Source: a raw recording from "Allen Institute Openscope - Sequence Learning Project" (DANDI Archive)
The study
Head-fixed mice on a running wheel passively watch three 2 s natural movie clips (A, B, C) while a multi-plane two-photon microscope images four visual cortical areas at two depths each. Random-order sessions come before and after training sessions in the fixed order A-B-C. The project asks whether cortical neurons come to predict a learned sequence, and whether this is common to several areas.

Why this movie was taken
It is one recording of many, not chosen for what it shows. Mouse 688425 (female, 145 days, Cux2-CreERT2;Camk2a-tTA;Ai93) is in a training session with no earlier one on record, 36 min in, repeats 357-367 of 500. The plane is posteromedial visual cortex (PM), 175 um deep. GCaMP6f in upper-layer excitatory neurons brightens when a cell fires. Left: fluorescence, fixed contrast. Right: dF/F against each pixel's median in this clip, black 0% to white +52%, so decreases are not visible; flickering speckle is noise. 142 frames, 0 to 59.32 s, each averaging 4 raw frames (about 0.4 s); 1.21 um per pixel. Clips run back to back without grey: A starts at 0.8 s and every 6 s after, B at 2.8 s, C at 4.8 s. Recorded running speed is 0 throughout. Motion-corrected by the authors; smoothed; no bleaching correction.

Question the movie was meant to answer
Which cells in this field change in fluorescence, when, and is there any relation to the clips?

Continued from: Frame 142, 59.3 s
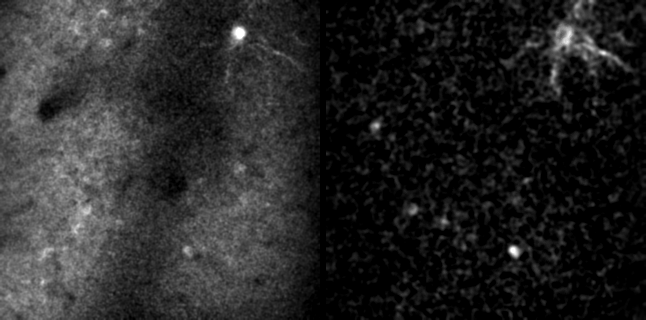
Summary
Layer 2/3 excitatory neurons in PM fire sparsely. Spikes admit calcium, which brightens GCaMP6f, and most active cells rise for a frame or two before fading. Small sets fire in turn, with near-silent stretches such as 3.4 s and 32.8 s. Many cells return in the same place at the same phase of the 6 s cycle. They differ from cycle to cycle mainly in whether they respond and how strongly, much like the precisely timed but stochastic spiking episodes described in visual cortex (PMC8397750).

One persistently bright neuron beside the dark band has longer bursts. It rises around nine of ten C onsets, missing 40.8 s and responding modestly at 53.4 s. In strong bursts, radiating branches brighten, probably dendrites loaded by back-propagating spikes. They fade within about a second, while the soma takes 1-3 s to fall by half, often into A. Its level between bursts is lower after 42 s, so dF/F against the clip median understates the 47.1 and 59.3 s bursts, when its raw signal rises by 75-80%.

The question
Yes, for many cells. Of 46 active sites (some are the bright neuron's branches), 27 repeat with the 6 s cycle more closely than 99% of shuffled versions; a random-order recording of this field, cut into the same 6 s pieces, gives 5 of 57. Examples: the edge cell beyond the bright soma, about 1.2 s into every C; the small cell below the lower dark patch, 0.4-0.7 s into most C clips; the B pair, about 1 s into B (16.0, 21.9, 27.8, 33.7, 51.5 s); the late-B neuron (4.6, 10.5, 34.5, 46.7, 58.7 s); the cell above the upper dark patch around the C-to-A switch (0.8, 6.7, 42.9, 48.8, 54.7 s); lower-edge cells early in A; and a far-edge cell late in A (8.4, 38.7, 44.6, 56.8 s). Some strong bursts, such as 13.9 s, occur once and show no relation.

The random-order recording, same mouse and field before training, suggests that images drive much of this. The edge cell fired in seven of eight C clips, the ring-shaped B cell in all four B clips (and once in A), the far-edge cell late in eight of nine A clips, and the upper-patch cell at the end of six of eight C clips, whichever clip came next. The bright neuron rose early in six of eight C clips and late in three of four B clips, none of those followed by C. Late-B and early-C images, adjacent in A-B-C, could therefore explain its start before C without anticipation. That mouse was mostly running and the clip is one minute long, so an added effect of learning remains untested.

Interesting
1. The persistently bright soma looks filled at rest, while a B-responsive cell is a ring with a dark nucleus (27.8 s). In other work nuclear GCaMP accompanies heavy viral expression and poor cell health, and lower expression may go with faster decay (PMC4177405), so its long decays may partly reflect the indicator. Moderately plausible, since out-of-focus light could fill the centre. Test with z-stacks, a nuclear marker and cell-attached recording.

2. Its level before each burst falls from its highest near 28 s to little more than half by 46 s, while the rest of the field and the focus hold steady. Firing between clips may have lessened, as with a drop in excitability or arousal. The decline is clear, its cause is not. Test with pupil recording and tracking over the whole session.

3. Cells that seem to respond to a clip's onset may really follow the end of the clip before it: the cell above the upper dark patch rises late in C at 6.3 and 54.7 s and, in random order, follows C's end. High confidence for this cell, open for the others that fire around A's onset. Test by averaging all random-order trials by the preceding clip.

